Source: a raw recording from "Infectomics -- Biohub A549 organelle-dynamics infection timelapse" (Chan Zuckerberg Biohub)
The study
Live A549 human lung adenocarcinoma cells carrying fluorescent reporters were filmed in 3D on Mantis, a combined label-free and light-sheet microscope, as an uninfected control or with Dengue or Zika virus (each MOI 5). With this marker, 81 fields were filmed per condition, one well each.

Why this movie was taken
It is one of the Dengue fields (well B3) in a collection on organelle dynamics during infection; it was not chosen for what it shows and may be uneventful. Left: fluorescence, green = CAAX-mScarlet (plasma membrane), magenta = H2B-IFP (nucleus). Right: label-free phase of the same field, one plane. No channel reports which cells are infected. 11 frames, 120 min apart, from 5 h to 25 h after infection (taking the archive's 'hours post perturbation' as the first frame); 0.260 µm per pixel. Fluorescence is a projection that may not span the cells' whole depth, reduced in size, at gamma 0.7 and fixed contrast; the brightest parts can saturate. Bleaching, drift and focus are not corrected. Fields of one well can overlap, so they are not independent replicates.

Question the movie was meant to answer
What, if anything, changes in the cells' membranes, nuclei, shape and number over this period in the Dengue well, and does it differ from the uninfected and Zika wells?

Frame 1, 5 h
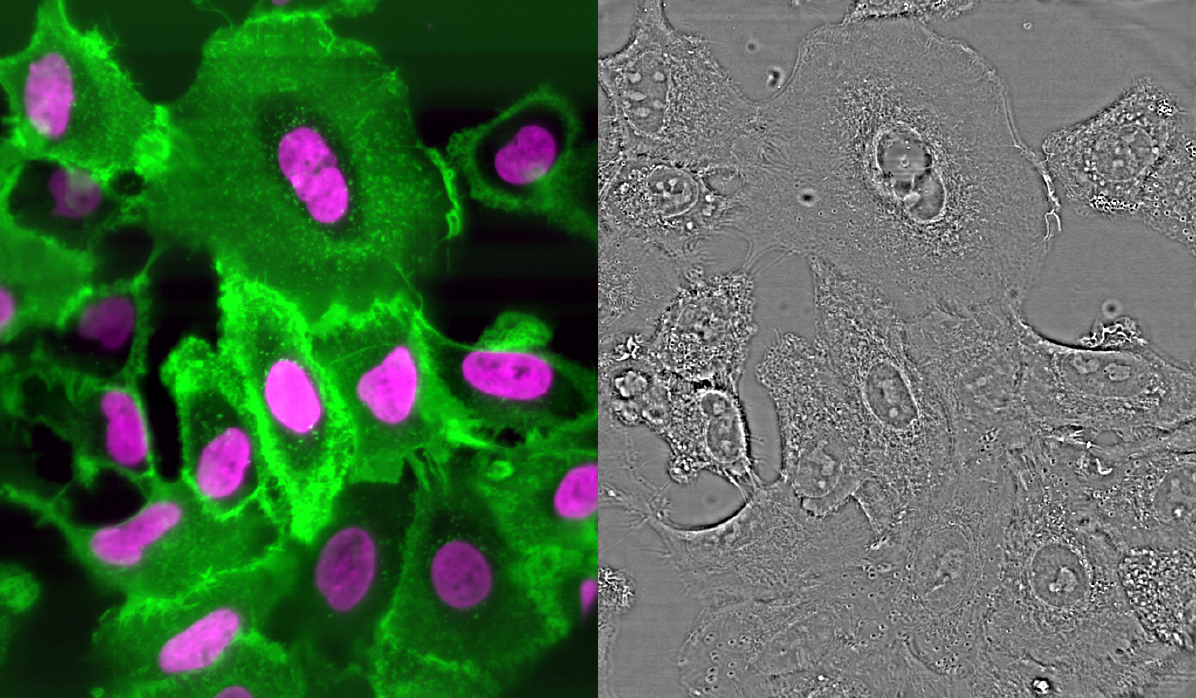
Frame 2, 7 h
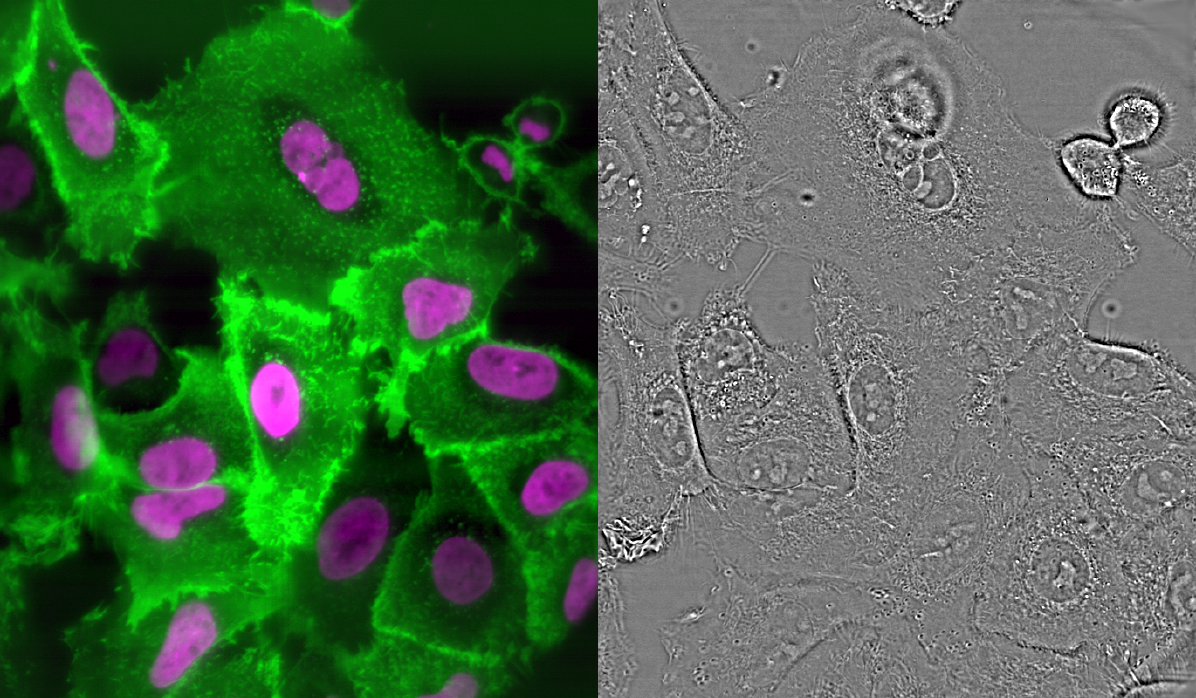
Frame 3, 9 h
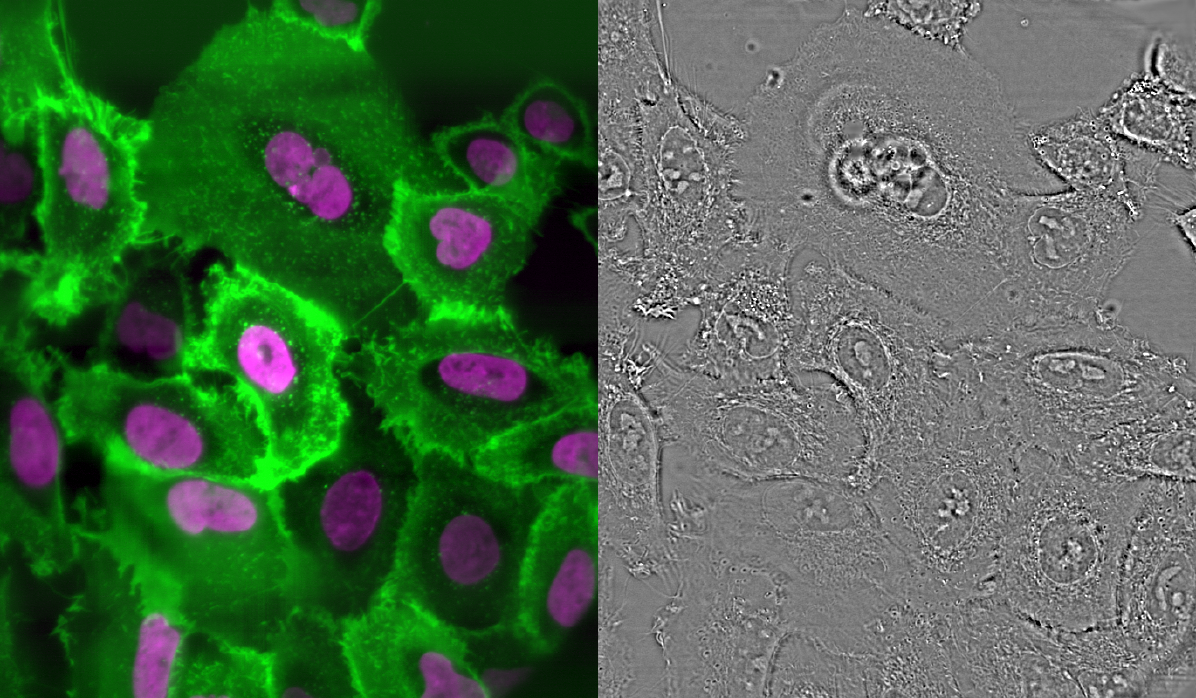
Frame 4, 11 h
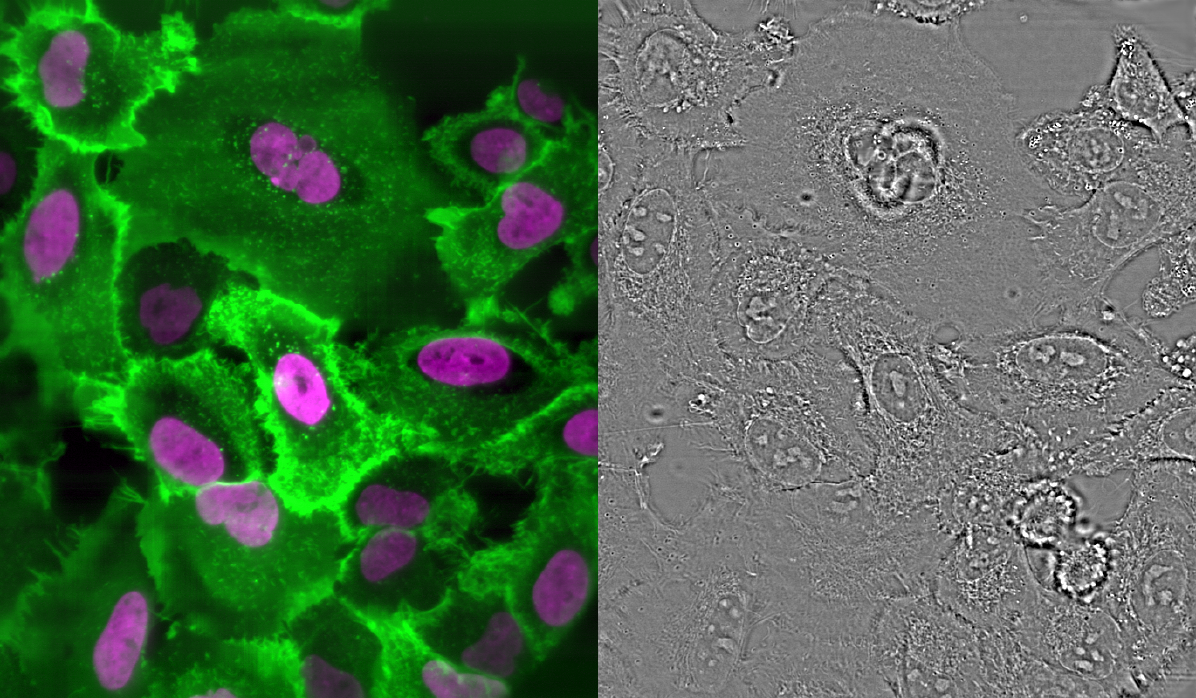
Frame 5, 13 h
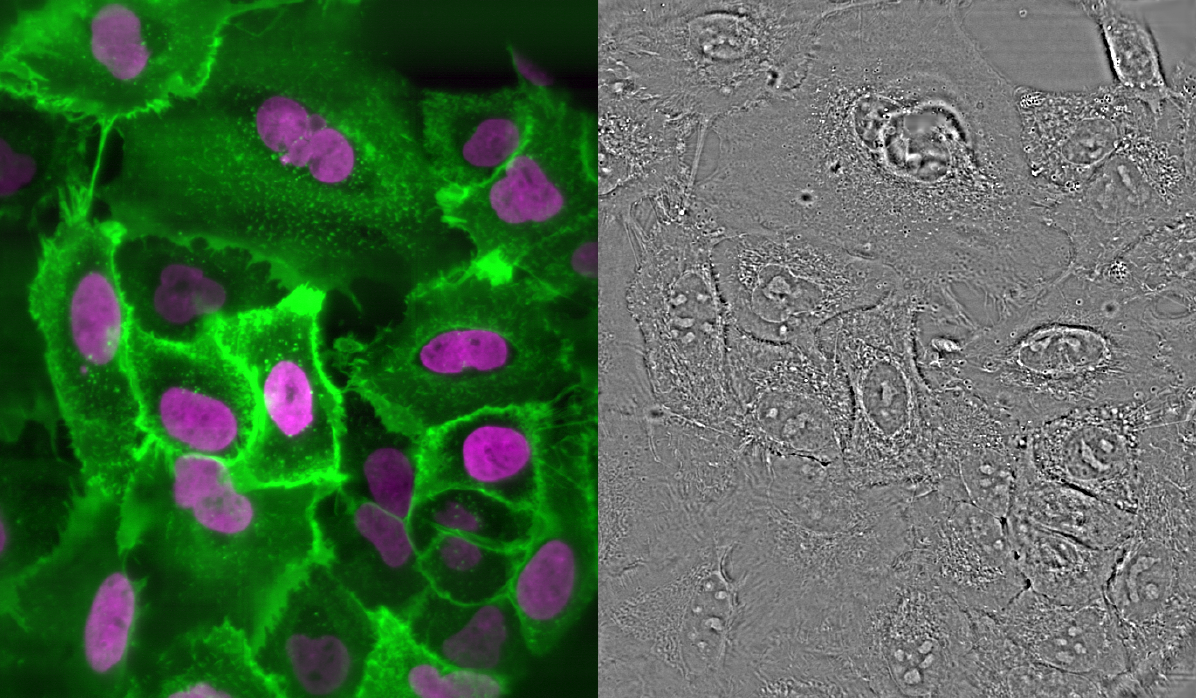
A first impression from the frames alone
Rounded bodies stay on the giant cell for about 12 h, then four small cells with intact nuclei appear beside it. Phase shows a body over the giant cell's nuclei from 5 h or 7 h to 17 h. It changes shape at every time point and has no matching H2B or CAAX outline. At 19 h a raised, compartmented cluster sits at the giant cell's side, and by 21 h it has flattened into four small cells with smooth nuclei. Inference: loosely attached or rounded cells lay above the projection, stayed viable, and then settled and divided, inserting where the giant cell had been spread. Two rarer readings deserve a test. The giant cell may have held internalised cells that were later released (cell-in-cell), or it may have budded off small cells, as has been proposed for polyploid giant cancer cells. Its two nuclei are still present afterwards, which argues against budding that consumed a nucleus. If cells can wait on top of another cell and rejoin the layer, nuclear counts from this projection would underestimate and then overestimate proliferation.

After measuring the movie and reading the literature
Cells perched on a giant cell probably rejoin the layer
A rounded body sat over a giant lung-cancer cell for about ten hours, invisible in fluorescence, and was gone when at least four extra living cells appeared beside it, most likely because perched cells dropped into the layer; one uninfected cell did something similar.

What could not be tested comes first: there are no z-stacks and no frames between 17 and 19 h, so the identity of the body and its descent are inferred. This is one event here and one parallel elsewhere.

A flat giant cell with two touching nuclei fills the upper middle of this Dengue field. In 6 of 6 frames from 7 to 17 h a rounded phase body lies over or close to its nuclei, changing form each time. Coarse texture there exceeds that over every other nucleus measured in those frames. Fluorescence shows no outline under it, and defocus rings at 7 h suggest that it lies above the plane.

At 19 h the body is gone and a raised cluster lies at the giant's side. One member is not a newcomer: the dim resident neighbour has most likely entered mitosis. At 21 h six nuclei stand where one stood, so at least four are extra.

The resident cannot have made them all, because the six hold 4.4 times its H2B. The giant did not bud them: its H2B is 1.81, 1.76 and 1.78 million units while the four hold 1.33 million. No interior nucleus is lost between 17 and 19 h. I first took the fourfold rise of the newcomers' projected H2B as a sign of descent, but ordinary divisions dip and recover likewise, so I withdraw it.

In one uninfected field a ringed body rests on a nucleus to 11 h; at 13 h it is gone, and a small outlined cell appears beside that nucleus and stays. Another body there became debris, and one in the Zika field came from a cell breaking up and never landed. So 2 of 4 lasting bodies, in 2 of 6 movies, were followed by new cells. Nothing points to Dengue, and the sample cannot give a rate.

I favour living rounded cells that came down (about 75%). Two founders dividing while perched is possible but unseen (0.3). Release from inside the giant (about 5%) lacks a vacuole rim, but the projection may miss the giant's upper part.

Viable floating cells that reattach are in print (PMC8124513), as are cells entering a layer from above (PMC4266671) and daughters returning after dividing out of confinement (PMC4696517). What remains is a single-event view, and a caution: counts from this projection can gain cells without births in view. The original stacks at 7-19 h would settle it.

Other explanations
1) The body is debris, and the four cells dropped from elsewhere above the field at the same time. For: 2 of 4 lasting bodies became or were debris. Against: coincidence in place and time, in two wells. About 13%.
2) Crawl-in within the plane. For: 2 h gaps. Against: no interior nucleus lost, nearest edge about 40 µm away, cluster is raised on arrival. About 4%.
3) Cell-in-cell and release. For: the body stays by the giant's nuclei; at 19 h the round compartment is tightly rimmed. Against: no vacuole rim at 7-17 h, defocus rings, no dented host nucleus. The projection may miss the upper part of the giant, so this is not excluded. About 5%.
4) Budding by the giant. Against: H2B 1.81, 1.76, 1.78M while the four hold 1.33M; both nuclear lobes persist. Below 1%.
5) Multipolar division of the resident. Against: 4.4 times its H2B; the bright pair has about twice its mean H2B level; three smooth H2B objects coexist with a mitotic figure. Below 2%.
6) Dengue effect. Against: the clearest parallel is uninfected; no infection label; numbers too small for a rate.

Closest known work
Nearest: PMC8124513 (opened): SW620, C33a and HeLa cultures shed viable floating cells that reattach, and C33a proliferates in suspension. Same: living non-adherent cells settle again. Differs: bulk floating cells replated, not A549, not followed perched on a neighbour. What is left as new is only the single-event view: about 10 h over one cell, then entry at its edge.
PMC4266671 (opened): uveal melanoma cells added on an endothelial layer insert at junctions and flatten. Same: entry from above. Differs: two cell types, added on purpose.
PMC4696517 (opened): MDCK cells leave micropillar confinement to divide and daughters return. Differs: brief mitotic escape.
PMC5505699 (opened): mitosis-driven entosis, a rival; most entotic cells are killed. PMC6199859 (opened): staurosporine A549 giant cells. PMC8334289 and PMC5546599: abstracts only (neosis after irradiation; A549 floating sublines).

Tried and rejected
Budding (giant H2B constant within scatter). Multipolar division. In-plane donors (by eye). Rise of projected H2B as evidence for descent: withdrawn, ordinary divisions show it too. Fine-scale phase score: did not separate bodies from cell edges, replaced by coarse texture over nuclei, which finds the three ringed bodies but also one granular cell and misses bodies away from nuclei. A ringed compartment in Dengue 002006 at 17 h is a dividing cell, not a landing. No z-stack available, so H2B or membrane inside the body could not be tested.

